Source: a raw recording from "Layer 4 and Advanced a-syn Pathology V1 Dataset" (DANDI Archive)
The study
The authors inject alpha-synuclein preformed fibrils, which seed Lewy-like aggregates, into mouse primary visual cortex (V1) and image neuronal calcium there in vivo, in layer 4 at 3-6 months and in another mouse line at an advanced stage.

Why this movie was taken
It is one of many runs in the collection, not chosen for its content: a spontaneous activity run in live Scnn1a-Cre:GCaMP8s mouse 1095, 4 months after injection. The file does not say whether this mouse got fibrils or was a control. Two-photon imaging shows GCaMP8s, a calcium indicator mainly in layer 4 excitatory neurons; it brightens when they fire and does not label aggregates. Left: fluorescence, fixed contrast. Right: same field, dF/F above each pixel's 30th percentile in this clip, black 0% to white +101%; fine speckle is noise, embossed edges are tissue motion. The clip is 150 frames, 0 to 59.6 s (clip time), from raw frames 2182-2781 of 3000 taken at 10 Hz; four are averaged per frame (0.4 s), so faster events blur. Frames were rigidly aligned (up to 5 px), resized and smoothed; bleaching was not corrected. Scale not recorded; the view may be rotated or mirrored.

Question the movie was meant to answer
Which cells in this field change in calcium signal during a spontaneous run, when, and are any changes shared between cells?

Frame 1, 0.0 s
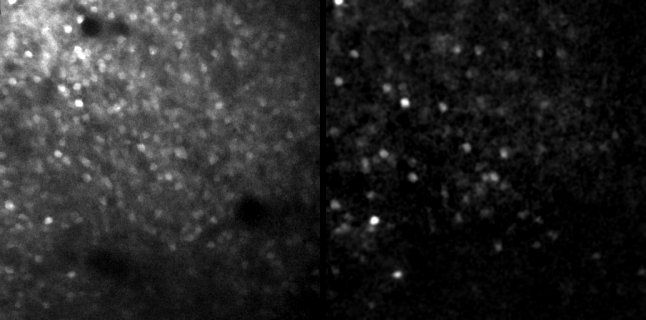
The tissue is living mouse V1, where layer 4 excitatory neurons, which express GCaMP8s here, are a main target of visual thalamic input. They also excite one another, answer to local inhibition and relay signals to other layers. When such a neuron spikes, calcium enters through voltage-gated channels and binds GCaMP8s, so the soma brightens and then dims as calcium is cleared. In other work, alpha-synuclein fibrils template misfolding of the neuron's own synuclein, which can disturb synapses and firing. This run asks which neurons fire without a designed stimulus, and whether they fire together; with the treatment unknown, it cannot by itself show pathology.

At the start, the network is sparsely active. Many small, packed somata are visible, but only a minority, perhaps twenty, stand clearly above their own baselines in dF/F. A few are near or at the top of the scale, probably after a burst of spikes, while others are raised modestly. These active cells are scattered among quiet neighbours, including one adjacent pair, but a single frame cannot tell shared drive from coincidence. The dark, unlabelled gaps are probably blood vessels. The brighter corner of the tissue is not matched by a broad dF/F rise, so it more likely reflects expression or optics than firing.

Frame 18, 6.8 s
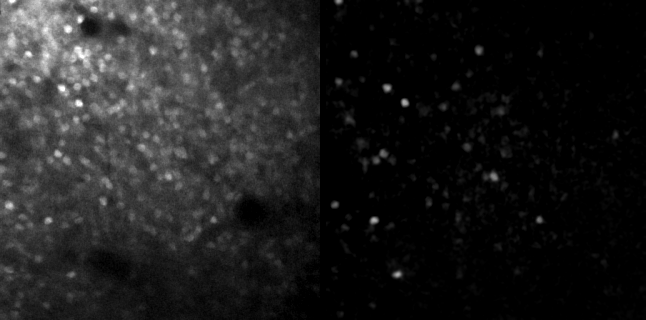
Layer 4 activity stays sparse, with individual neurons following their own time courses. The two strongest cells stay near the top of the scale until 6.0 to 6.4 s, then dim by 6.8 s. GCaMP8s usually decays well within a second or so after a brief burst, so they were probably still spiking repeatedly rather than fading from one earlier event, although the top of the scale hides fluctuations.

Other cells turn over. One of the adjacent pair strengthens by 4.4 s while its partner stays weak, and then it declines. A soma beside the upper-left strong cell climbs from 5.2 s and peaks at 6.0 s, while that neighbour is still near its maximum, and both then dim together. That order allows partly shared input of different strength, and gives no sign that one cell suppresses the other. The lowest bright neuron instead dips near 5.2 s and recovers by 6.4 s, probably through renewed firing.

By 6.8 s the diffuse signal between somata has also dropped across the field. Tissue moved near 5.6 s but had settled by 6.0 s, and the pattern of quiet somata holds steady during the drop, so less activity in axons and dendrites is plausible. I would still not call the decline a shared silencing.

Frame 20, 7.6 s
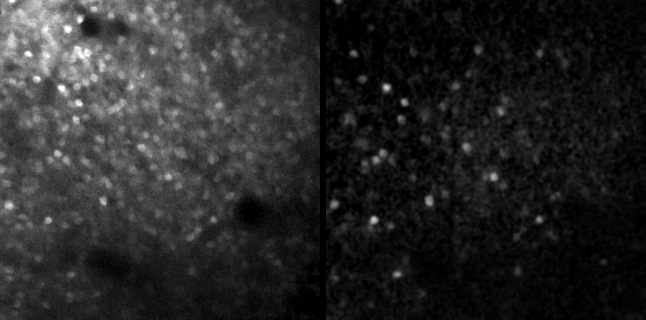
Layer 4 now shows its first hint of shared recruitment. Between 7.2 and 7.6 s, several separated neurons gain calcium together, including a cell beside one of the early strong pair and two in mid-field, while weak diffuse signal returns between somata over much of the field. Near-simultaneous rises in cells and neuropil would fit a common input, such as thalamic drive, recurrent excitation or a change in arousal, reaching axons and dendrites as well as the few somata pushed to spike. Because the neuropil lifts in a single 0.4 s step, a small focus shift remains a plausible alternative.

The response is selective, however. One lower-central neuron was already climbing at 7.2 s, before the diffuse rise, so it probably began firing on its own. Some already active cells hold steady, while one of the strong pair and the lowest bright neuron dim, which a uniform brightening would not produce. Most somata stay near baseline, so any shared drive recruits only a subset.

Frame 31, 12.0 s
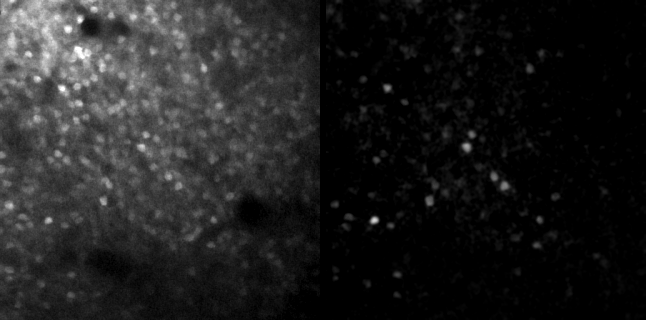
The recruitment that began near 7.6 s spreads briefly and then breaks up into individual time courses. By 8.4 s, more neurons right of centre have gained calcium, but the active cells do not peak together. One of the adjacent pair peaks near 8.4 s, the central neuron is strongest from 8.4 to 9.6 s, and a cell above and to its right peaks near 9.6 s. A lower-left neuron stays high throughout and is strongest around 10.4 to 11.2 s. This weakens the case for one synchronous burst; a loose rise in excitability, with local synapses and inhibition setting each cell's timing, fits better.

By 12.0 s most recruits and the diffuse signal have faded, consistent with less spiking and calcium clearance, although focus could contribute to the diffuse loss. Selected cells run against that decline: the soma beside the early strong upper-left cell and a lower-central one dim, then recover by 11.2 s, probably through renewed firing. Of two neighbours right of centre, one jumps from near baseline at 11.6 s while the other stays level, so they need not share a trigger.

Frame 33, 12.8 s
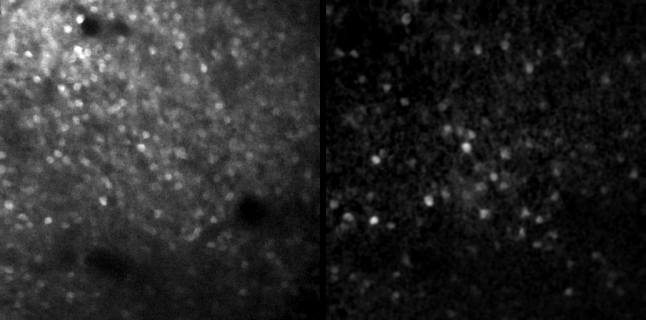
Layer 4 enters a second episode of partly shared activity, about five seconds after the first. Diffuse signal returns between somata by 12.4 s, and over the same two frames scattered, previously dim neurons gain calcium: several right of and below centre, one beside the still-bright central cell, and a few toward the upper edge. A left-sided neuron also climbs steadily to 12.8 s. The stepwise recruitment fits a common rise in excitatory drive, probably thalamic, recurrent or arousal-related, that carries only some cells past spike threshold. The diffuse lift is weakest at upper left and stronger elsewhere, and the quiet somata stay as distinct as before, so real axonal and dendritic activity is a better reading than a focus shift.

Neurons already active do not follow it uniformly. The central and lower-left cells stay high, so they probably keep spiking, while the soma beside the early strong upper-left cell fades. The two neighbours right of centre have separate courses: one peaked at 11.6 s and is declining, the other rises to a peak at 12.4 s and then eases. Any shared input did not set the same timing.

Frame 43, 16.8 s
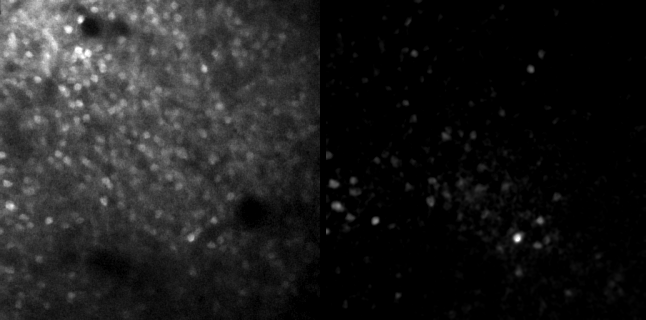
The second episode in layer 4 moves on to other neurons rather than building into a synchronous burst. The central and left-sided cells lose most of their calcium by about 14.0 s, so their spiking probably stopped or slowed. Several upper-field neurons and one beside the lower-right dark gap strengthen at 13.6 to 14.0 s. The neuron below centre on the left stays high until 14.8 s, and the lower-left one dims, then recovers by 15.6 s. Such staggered timing again suggests loosely shared excitability shaped by local input and inhibition.

Between 16.0 and 16.8 s, diffuse signal falls over most of the field, lasting longest in a band from the left edge toward the lower right, while one lower-right neuron brightens strongly and a left-edge group rises and then fades. The lone bright cell probably fired a burst: its soma is already visible when quiet and its neighbours do not change with it. The quiet somata keep their pattern and sharpness across the drop, so falling axonal and dendritic activity explains it at least as well as a focus shift. That is less local drive, not silence. The left-edge rise is too brief to call shared firing.

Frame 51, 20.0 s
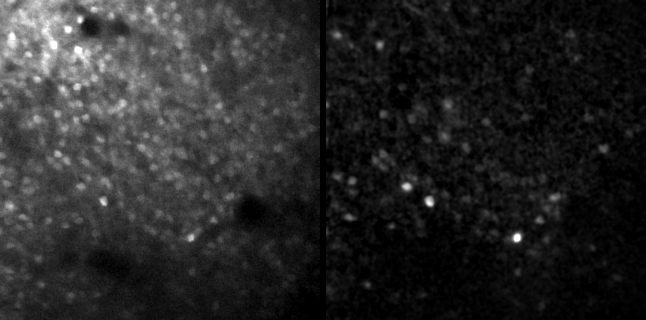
Layer 4 firing now concentrates in a few neurons that build or hold calcium while most somata stay quiet. The lower-right neuron, which I read as firing a burst at 16.8 s, dips slightly at 17.2 s but stays near the top of the scale through 20.0 s. For GCaMP8s that probably means continued spiking, not slow clearance of one burst.

Two nearby neurons left of centre also climb from 18.0 s: one emerges from near baseline, the other from a weak signal, and both are strong by 20.0 s. They keep rising while the diffuse signal falls at 18.8 s and returns by 20.0 s, so focus alone does not explain them. Shared local input or mutual excitation is plausible, but one pair could be coincidence.

The left-edge group largely fades by 17.2 s, supporting caution about that rise. An upper-left neuron brightens only at 19.6 s, so timing remains staggered. The fluctuating neuropil is not yet a convincing third episode.

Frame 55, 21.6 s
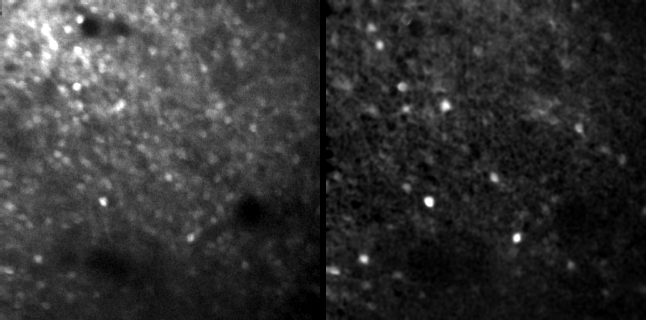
Layer 4 shows a possible third episode of recruitment, while the pair left of centre separates. One partner stays at the top of the scale through 21.6 s, so it probably keeps spiking; the other dims from 20.8 s and is weak by 21.6 s, as expected when firing slows and calcium is cleared. Any shared input or mutual excitation therefore did not keep both active. The lower-right neuron stays high, consistent with continued spiking.

A neuron in the upper middle gains calcium gradually before brightening strongly at 21.6 s, and another near the centre emerges at 21.2 s and strengthens. Both start before the diffuse signal jumps, so they are the best candidates for new firing. At 21.6 s scattered neurons at lower left, upper left and upper right also brighten as neuropil lifts across the upper field. Common excitatory drive could do this, but the tissue texture changes in the same step, so a focus shift may contribute or bring other cells into view.

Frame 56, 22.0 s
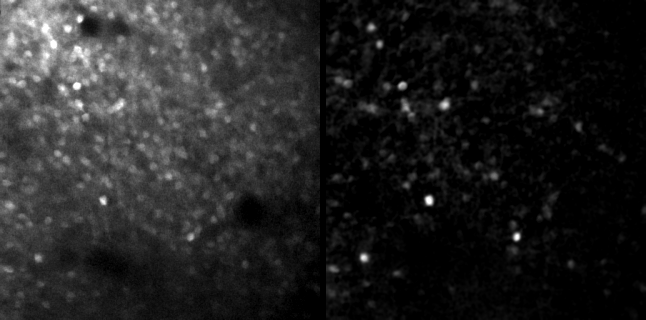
Layer 4 neurons keep their selected activity while the apparent shared lift disappears. The diffuse signal that rose at 21.6 s collapses across most of the field within one 0.4 s step. GCaMP8s can dim quickly when firing stops, but the tissue texture changes again and many somata look crisper, so a passing focus or tissue shift is the likelier cause. This weakens my earlier reading of a third recruitment episode.

Several neurons stay bright through that reversal: the persistent left-of-centre cell, the lower-right and lower-left cells, the upper-middle cell and a few at upper left. Their signal is therefore not just the diffuse lift, and it probably reflects continued spiking or calcium not yet cleared. The central neuron and one toward the right dim, consistent with slower firing, though focus could contribute. Faint somata at upper left and mid-field stand out only as the texture changes, so I would not count them as newly recruited.

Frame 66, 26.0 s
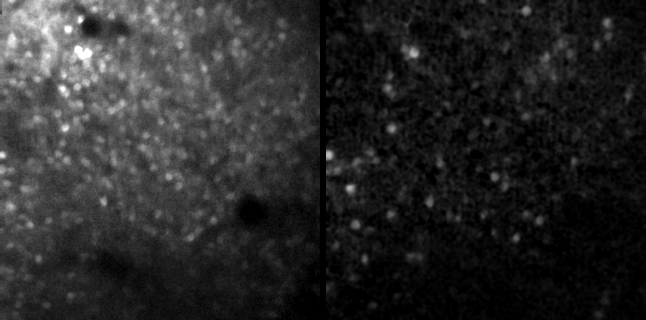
Layer 4 hands its activity to a new set of neurons over these four seconds, without a synchronous burst. The left-of-centre cell drops to half by 22.8 s and the upper-middle cell fades over the next second or so, as expected when spiking stops or slows and calcium is cleared. The lower-right neuron eases only gradually and is still clearly raised at 24.0 s, which suggests that its spiking slows rather than stops.

The central neuron, weak at 22.0 s, brightens strongly by 24.0 s and stays high at 24.8 s, probably through a renewed burst, then declines. By 26.0 s two touching neurons below the upper-left dark gap are bright, a left-edge cell has risen since 25.2 s, and other left-sided cells have joined. Shared local input could recruit these neighbours, but tissue motion makes this tentative.

Many faint somata stand out against very dark surroundings at 22.8 to 23.2 s. The quiet tissue there matches the usual plane, so some of them may be genuinely raised. They are lost when movement blurs the tissue from 24.0 s, so neither their loss nor the returning diffuse signal shows network silencing and recovery.

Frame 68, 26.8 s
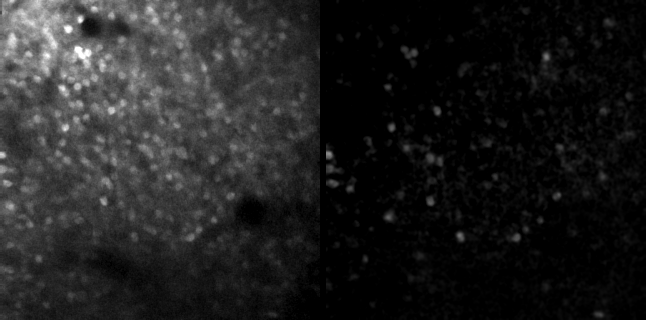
Brain movement, rather than a change in layer 4 firing, probably dominates this interval. At 26.4 s the tissue blurs and dF/F takes on an embossed texture; by 26.8 s the somata are crisp and the diffuse signal has dropped over most of the field, most strongly at upper left. This repeats the earlier focus shifts, perhaps because the mouse moved, although behaviour is not shown. The touching pair below the upper-left dark gap now resolves into a cluster of three or four dim somata, so its apparent loss of calcium, and my tentative reading of shared input there, are both uncertain.

Some neurons remain above baseline on both sides of the shift, including a left-edge cell, one at mid-left and one below centre, so their calcium is probably genuinely raised. Other somata at mid-left and lower centre stand out only at 26.8 s. They may have begun firing or simply come into the imaging plane, so I would not count them as a recruited group yet.

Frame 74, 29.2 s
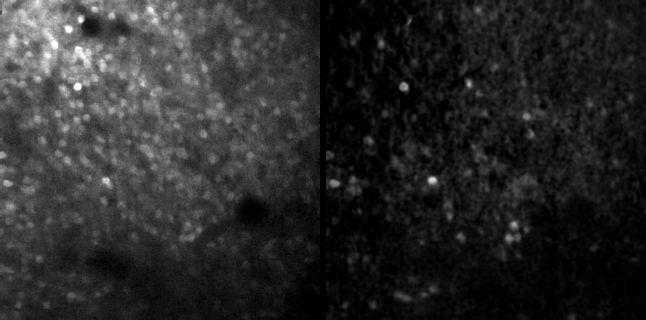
Layer 4 enters its quietest stretch so far, then restarts abruptly. From 27.2 to 28.8 s the raised neurons at mid-left and below centre fade stepwise to near baseline, and few others replace them. The fluorescence texture stays steady and crisp through these frames, so the fading somata probably reflect slower firing and calcium clearance rather than continuing movement. Diffuse signal keeps falling through the same steady frames, so the surrounding axons and dendrites were probably quiet too.

At 29.2 s neuropil lifts by up to a fifth, most in the upper right and least at lower right, while about nine neurons brighten in the same step, notably one at upper left, one left of centre and a small group at lower centre. The quiet somata stay in place and keep their pattern, so a shared rise in excitatory input is likelier than focus. The left-of-centre cell was faintly raised at 28.8 s and a left-edge cell was recovering from 28.4 s, so a few neurons led the others slightly. The upper-left cell also stands out sharply in raw fluorescence, consistent with a burst.

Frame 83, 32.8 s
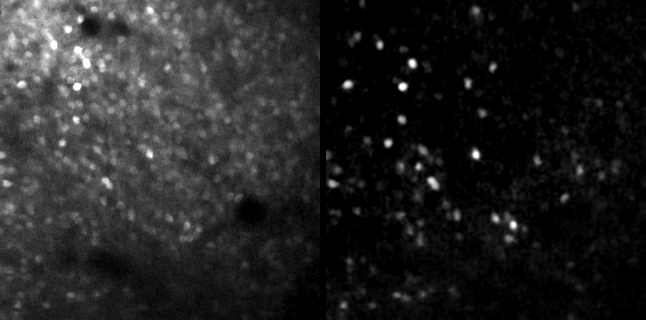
Layer 4 switches into its clearest shared activity so far: a rapid joint onset followed by further recruitment. Neurons raised at least 25% above their surroundings go from one at 28.8 s to about 20 at 29.6 s, 31 at 30.4 s and 36 at 32.0 s, well above the 19 reached earlier. The upper-left neuron strengthens at 29.6 s and is at the top of the scale from 30.4 s. By 30.4 s a far-left cell and a mid-left cell are strongly raised, while the neuron just above the upper-left one climbs until about 31.6 s. A central neuron, touching the one active in the first episodes, reaches the top by 32.0 s.

Others differ: two neurons right of centre fade by 31.2 s, one above the central cell peaks then, and a small cell beside the left-of-centre neuron peaks at 32.0 s. Common excitatory drive, from thalamus, arousal or perhaps a change in gaze, then spread by recurrent excitation and shaped by local inhibition, would fit.

At 32.8 s the diffuse signal falls without any change in the quiet somata, and most recruits stay bright. The recruitment is therefore somatic firing, not neuropil or focus.

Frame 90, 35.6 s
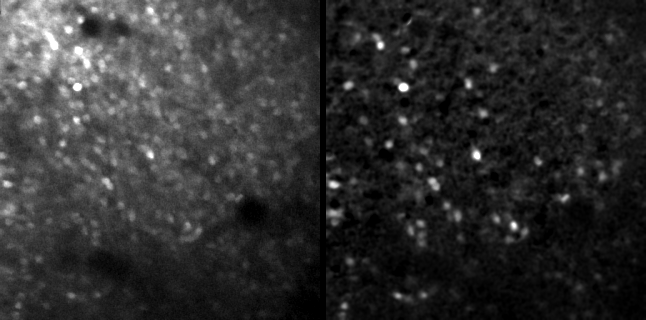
The shared activity in layer 4 continues as a sustained episode, with about 30 neurons still raised throughout these three seconds. Because GCaMP8s clears faster than this, they probably keep spiking under a maintained common drive. Individual levels differ within it. Of the two neighbouring upper-left neurons, the upper one fades gradually after 33.2 s, while the lower one stays at the top of the scale, as it has since 30.4 s. The lower cell probably keeps firing as its neighbour slows, so input to the two is not identical.

Others are staggered too. A lower-central neuron peaks near 33.6 s; the cell just above the central neuron and one nearer the upper-left edge strengthen by 34.4 s, but only the latter holds to 35.2 s. The mid-left neuron declines after 34.4 s. The central neuron stays at or near the top of the scale, so saturation may hide its fluctuations. Local excitation and inhibition acting on one lasting rise in excitability would fit.

At 35.6 s diffuse signal returns with an embossed texture, so tissue movement is likelier than a new network event; the number of raised neurons does not change.

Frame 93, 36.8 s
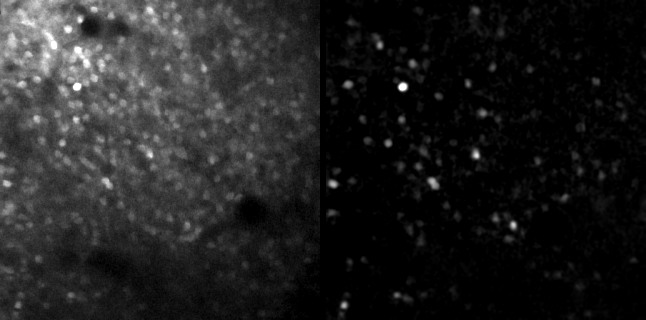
Layer 4's shared activity begins to ebb over this second, from about 32 raised neurons at 36.0 s to 19 at 36.8 s, leaving a few with high calcium. The lower of the two upper-left neurons stays at the top of the scale throughout, so it has probably kept spiking since about 30.4 s, although saturation could hide a partial decline. The central neuron holds until 36.4 s and dims only in the last frame, as expected when firing slows and calcium is cleared. The touching pair left of centre strengthens slightly at 36.0 s and then weakens together, which allows brief shared input but is a small change. A lower-left corner neuron brightens against the general decline and peaks at 36.4 s, probably through its own firing.

The diffuse signal falls stepwise, fastest at 36.8 s. The embossed texture has gone by 36.0 s, and quiet somata hold steady through the later drop, so fading axonal and dendritic calcium probably contributes alongside the dimming somata. This looks like common drive weakening unevenly, not coordinated silencing.

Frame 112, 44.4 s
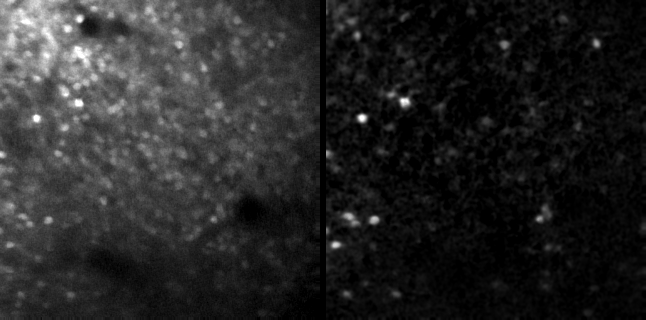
Layer 4 ends its shared activity together and, after a quiet gap, brings up a different set. About 25 neurons are raised at 38.0 s but only four by 40.0 s. The persistent upper-left neuron stays at the top of the scale until 38.8 s. The cell just below it, active since about 31.6 s, dips near 36.8 s and returns to the top at 38.0 s, probably by firing again, before fading by 39.6 s. The central neuron and the touching pair hold until 39.2 s. Tissue moves at 39.2 to 39.6 s, but the same somata remain visible afterwards at lower brightness, so slower spiking and calcium clearance are likelier than loss of the plane.

The next set starts piecemeal. A mid-left neuron, only weakly raised before, is strong from 42.0 s, a lower-left cluster strengthens, and two cells beside the lower-right dark gap and two in the upper right appear. By 44.4 s the two neurons that dominated the first seconds are both strong again after staying low since about 17 s: the upper-left one, which lies between the two recently active cells, jumps in one step, and the lower-left one has climbed from 42.4 s. Common input returning to both would fit, but one joint rise could be coincidence.

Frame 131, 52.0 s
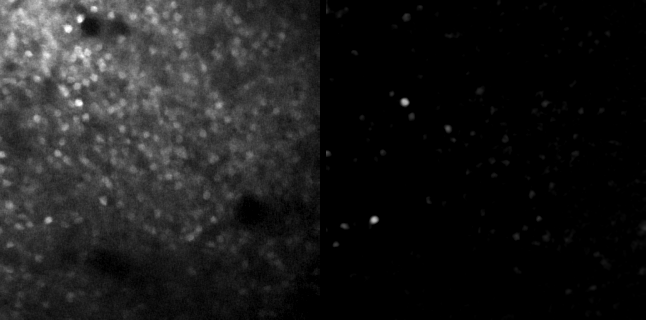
Layer 4 activity narrows to a few persistent neurons, including a small neighbouring cluster at upper left. The neuron that had just resumed firing there reaches the top of the scale by 45.6 s, stays near it to about 50.4 s, then dims but remains raised, so it probably spiked repeatedly. Its upper neighbour brightens alongside it at 45.6 to 46.8 s and fades sooner; the cell just below emerges clearly at 49.6 s. This overlap fits partly shared input or mutual excitation, with separate inhibition.

Elsewhere, the mid-left neuron dims in stages and is low by 47.2 s, and the two upper-right cells fade, while the early strong lower-left neuron stays high throughout, again alongside the upper-left one. A second cell near the left edge is also strong around 46 to 47 s. A cell left of centre brightens sharply at 50.0 s and dims by 52.0 s, probably after a short run of spikes.

Tissue movement from 48.4 s blurs the field, and diffuse signal rises at 49.6 s before somata sharpen again, so that rise is doubtful. The further fall to near darkness at 52.0 s comes with a steady texture and fewer raised somata, so activity probably did decline, although a few neurons plainly keep firing.

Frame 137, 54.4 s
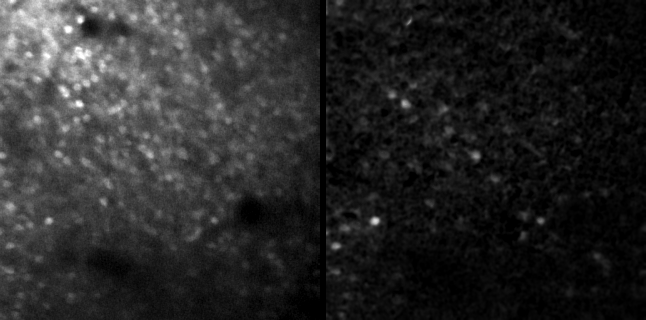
Layer 4 resumes sparse firing in a short sequence of neurons, with no field-wide volley. A cell left of centre gains calcium from 52.8 s, peaks near 53.6 s and is almost gone by 54.0 s. A more central neuron jumps from near baseline at 53.6 s, stays high at 54.0 s and dims by 54.4 s. Each course fits a brief burst followed by rapid calcium clearance. Two cells beside the lower-right dark gap also rise by 53.6 s, so some common drive is possible.

The persistent upper-left neuron weakens until 53.2 s, strengthens at 53.6 to 54.0 s, then dims, probably after renewed spiking. Its lower neighbour rises weakly from 53.2 to 53.6 s, and the upper one emerges by 54.4 s, keeping partly shared local input plausible. The lower-left neuron stays bright throughout, suggesting sustained firing.

Diffuse signal returns as the tissue softens and takes on an embossed texture, so movement probably contributes; it is weak evidence for network-wide activation.

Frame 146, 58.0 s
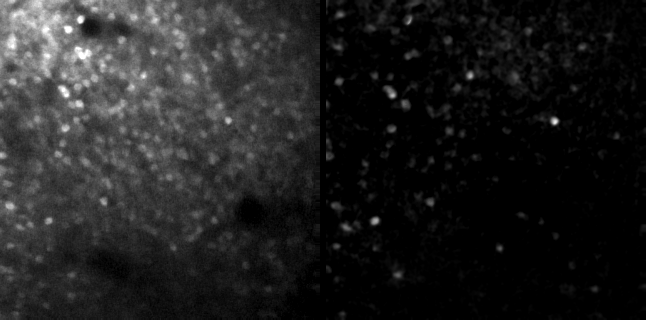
Layer 4 goes through one more brief, loosely shared recruitment and then hands over to a neuron on the right. Of the two upper-left neurons active at 54.4 s, the upper one strengthens by 55.2 s and is near the top of the scale at 55.6 s, while the lower changes little. Two cells left of centre rise alongside it, and a right-of-centre cell joins at 55.6 s. These rises persist or grow as the diffuse signal falls, so common excitatory drive with local weighting fits better than focus.

By 56.8 s most of this set has dimmed, including the cell beside the lower-right dark gap and the long-active lower-left neuron, as expected when spiking slows. The right-sided neuron, just emerging then, reaches the top of the scale at 57.2 s, holds at 57.6 s and is still bright at 58.0 s, clear in raw fluorescence too, so it probably fired a strong burst.

The many faint somata at 57.6 to 58.0 s appear as the tissue sharpens and diffuse signal nearly vanishes, so they are probably a focus effect rather than new recruits.

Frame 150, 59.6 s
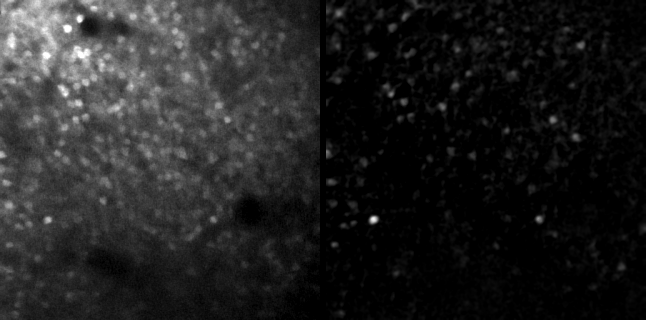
Layer 4 ends the clip as it began, with a few neurons firing on their own schedules. The right-sided neuron loses much of its signal by 58.4 s, then stays modestly raised, as expected if its burst ended and some calcium or slower spiking remained. The long-active lower-left neuron, dimmest at 58.4 s, recovers and is near the top of the scale at 59.2 to 59.6 s, so it probably resumed firing. A cell beside the lower-right dark gap, faint at 59.2 s, stands out in dF/F and raw fluorescence at 59.6 s, as does a weaker one below the right-sided neuron; one frame cannot show whether they share input.

The diffuse rise at 58.8 s comes with blurred, embossed tissue and fades as somata sharpen, again favouring movement over network activation.

Across the minute, the field shows sparse turnover interrupted by one sustained shared episode, from 29.2 s to about 39.6 s, in which roughly 30 neurons rise within a few seconds and are mostly quiet again by 40 s. Even then most somata stay near baseline, so it is a subset driven together rather than a field-wide volley.

